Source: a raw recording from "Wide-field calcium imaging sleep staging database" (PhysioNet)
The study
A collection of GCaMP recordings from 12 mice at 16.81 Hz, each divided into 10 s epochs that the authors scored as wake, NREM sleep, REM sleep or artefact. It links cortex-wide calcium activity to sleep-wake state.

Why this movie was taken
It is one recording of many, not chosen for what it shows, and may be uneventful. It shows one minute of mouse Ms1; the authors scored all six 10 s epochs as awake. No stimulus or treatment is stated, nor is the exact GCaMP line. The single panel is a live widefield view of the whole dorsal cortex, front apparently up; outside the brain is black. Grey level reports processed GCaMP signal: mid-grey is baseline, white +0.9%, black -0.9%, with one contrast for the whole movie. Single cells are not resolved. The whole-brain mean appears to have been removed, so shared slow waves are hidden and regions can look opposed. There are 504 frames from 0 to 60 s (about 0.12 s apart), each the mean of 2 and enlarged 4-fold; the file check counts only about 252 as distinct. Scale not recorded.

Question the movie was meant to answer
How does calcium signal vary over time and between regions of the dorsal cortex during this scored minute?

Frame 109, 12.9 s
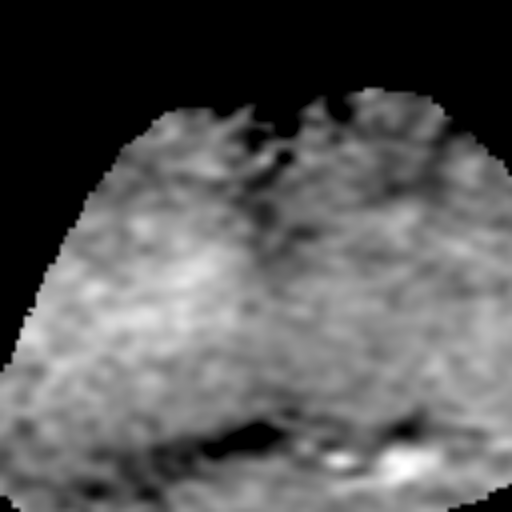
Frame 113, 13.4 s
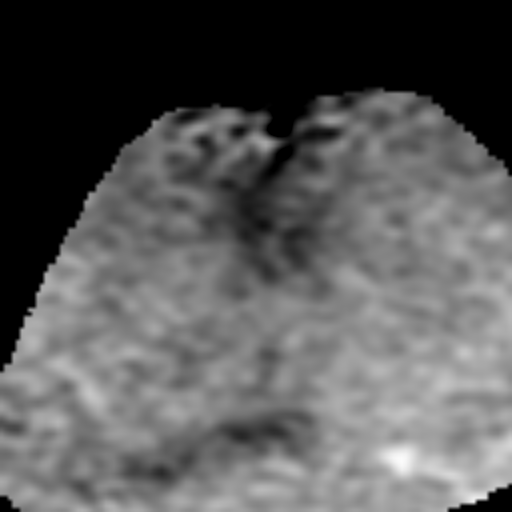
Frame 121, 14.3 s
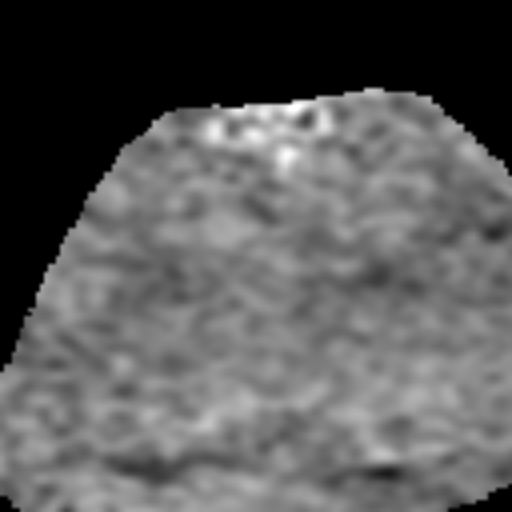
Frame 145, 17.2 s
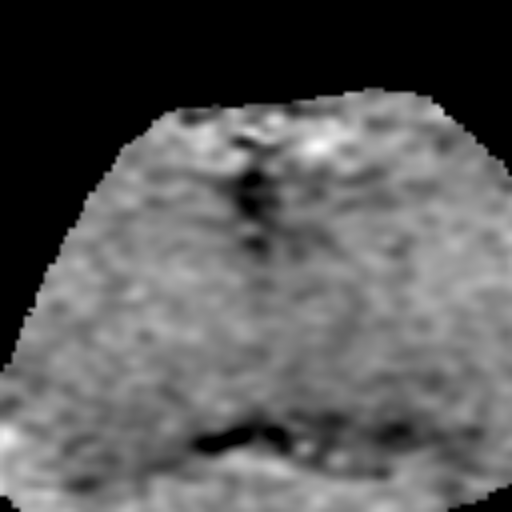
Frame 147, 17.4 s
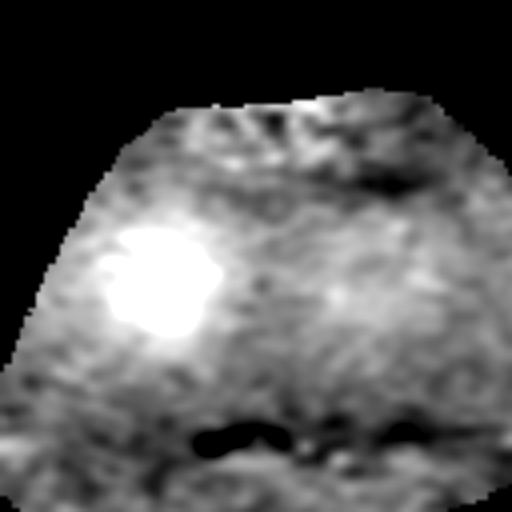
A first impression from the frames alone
Frontal lowering repeatedly accompanies sensorimotor rises, and it leans right while the rises lean left. Seen: frontal signal falls with the rises at 12.9, 17.4, 20.0, 27.9, 41.2, 58.6 and 59.8 s, sometimes in the same step and sometimes up to half a second later, and outlasts most of them. In several events (17.4-18.8, 20.8, 29.0, 58.7 s) the low is right-weighted, opposite to the stronger sensorimotor side. The notes record each bias but do not join them into a diagonal arrangement. Mean removal from the largest visible burst would lower other areas by only about 0.1%, less than the falls. Inferred: movement-related frontal suppression, a shared drive, vessel absorption or brain tilt could each produce it. A rigid tilt or rotation is a serious rival because it would naturally give opposite signs on a diagonal.

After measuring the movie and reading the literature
Right-front dimming during bursts is partly vein-linked
In one awake mouse a fixed spot at the right front of the cortex dims in most bursts of central sensorimotor activity, about half of that dimming in this minute follows signals from the large vessel-like bands at the back of the brain, the cause of the rest is unknown, and there is no good evidence that the dimming switches sides with the burst.

Three things limit this finding. The proposed diagonal has no real test: of 37 bursts in four minutes of mouse Ms1, 32 are stronger on the left, and of the 5 stronger on the right, 3 still have the deeper low on the right. Maps without mean removal, reflectance and registration offsets do not exist in these files. And it is one mouse: the awake parts of Ms3 and Ms8 gave 3 usable bursts and no significant fall.

What is seen: when central sensorimotor cortex lights up, the right front darkens in 7 of 8 bursts in this minute and 29 of 37 overall. The mean fall here is 0.19% (p 0.009 against random times); it is reliable in fc4 and fc5 but not fc11. The left front falls less, and both sides fall in only 20 of 37. New falls are absent or small at 20.0, 41.2 and 59.8 s. Many lows come without any burst.

What it may be: the low shares its time course with vessel-like bands at the rear rim, probably the transverse sinus (inferred). In this minute they explain 61% of right-frontal variance, and the link holds away from bursts (r -0.76). A long plateau from 42 to 58 s moves front, midline and rim together, and the 58.6 s 'low' is largely its end. Fitting the bands on quiet frames only, then removing them, halves the right-frontal fall and leaves the left and medial falls no longer significant, while the bursts survive. That points to blood or slight brain displacement for a large part. It does not finish the job: a right-frontal residual remains in main (-0.10%, p 0.014) and fc5, and in fc4 under one of two versions; the two bands alone explain little in fc4 and fc5.

The residual always has its minimum on the same rows, as a fixed vessel, a fixed one-sided cortical response or uneven optics would. Mean removal may exaggerate it: the visible burst supplies at most 0.06% of the frame mean, but a hidden cortex-wide rise is not bounded by that.

The nearest published result opened is a frontal territory that separates from posterior cortex with behaviour (PMC10592480); suppression of a motor area after sensory excitation is known in a task (PMC8285666), and fast movement-linked vein signals are known (PMC11931294). The source paper was not available.

Commitment: mainly non-neural about 50%, real uncrossed frontal lowering 25%, mean removal 20%, crossed suppression 5%. 'Artefact' is the best single label, not a proven one.

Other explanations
1. Real frontal lowering with a fixed right bias, not crossed: about 25%. For: the residual right-frontal fall above. Against: fixed narrow row; right front crosses threshold before left central at 12.5 and 58.3 s by about one frame; frequent lows without bursts; no reflectance control.
2. Mean removal making a smaller frontal rise look like a fall: about 20%. For: frame mean nearly constant (SD 0.007%); front opposes back in Ms3 and Ms8 correlation maps. Against: one value subtracted per frame cannot itself make a local right streak.
3. Real crossed suppression: about 5%. Against: 3 of 5 right-dominant bursts still have the right front deeper. The positive point, r -0.38, p 0.02, is expected if big bursts, always left-dominant, also bring bigger right lows.
4. Rigid tilt or rotation (part of the 50% above): left and right rear bands move in opposite directions at 12.9 and 58.6 s, which fits, but central bursts survive the same regression, so it does not make the whole pattern.

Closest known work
All read as matched passages, not in full.
Nearest for the signal: PMC10592480 (opened): in awake mice the anterior lateral frontal cortex is a separate territory whose fluctuations shrink in locomotion and which desynchronises from posterior cortex at rest. Same: front/back separation tied to behaviour. Differs: trial average shows minimal net activation, not a right-sided drop.
PMC8285666 (opened): whisker stimulus excites somatosensory areas, then orofacial sensorimotor cortex is transiently suppressed, with firing-rate confirmation. Same: sensory rise then motor-area lowering. Differs: learned task, other area.
PMC11931294 (opened): locomotion causes an early haemoglobin fall in large draining and meningeal veins. Same: fast movement-linked vein signal. Differs: less blood should brighten uncorrected fluorescence, so the sign is not explained directly.
PMC12119086 (opened): GFP without activity sensing changes with locomotion in V1 and ACC. Differs: mostly rises.
PMC10120783 (opened): secondary motor cortex becomes more connected at spontaneous locomotion start and stop; no such frontal fall in the passages read.
Left as new: only the fixed right-sided residual fall in one mouse, cause unknown.

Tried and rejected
Tests the claim needs: (1) burst-locking against random times: done, positive in 3 of 4 Ms1 minutes for the right front. (2) Side flip: done, not seen, underpowered, 5 bursts. (3) Removal of non-cortical signal with held-out quiet-frame fit: done, mixed. (4) Other mice: done, 3 bursts in all, uninformative. (5) Maps without mean removal, reflectance, registration offsets: cannot be run, the files hold processed signal only.
Could processing make it? No projection is involved. Averaging of 2 frames and 4-fold enlargement cannot create a sub-second regional fall; consecutive frames do not repeat (despite the stated 252 distinct) and clipping is under 0.3%. The authors' mean removal and unknown haemoglobin correction could create or exaggerate it. The excerpt is one minute of a longer recording, selected for state changes, so frequency cannot be generalised.
My first reading, that the rear bands account for the low, was too strong: a full-minute fit left little correlation, but the held-out fit leaves about half on the right. The rear rim signals also carry some central variance (R2 0.43 and 0.28 for bands), so they partly track movement or activity.

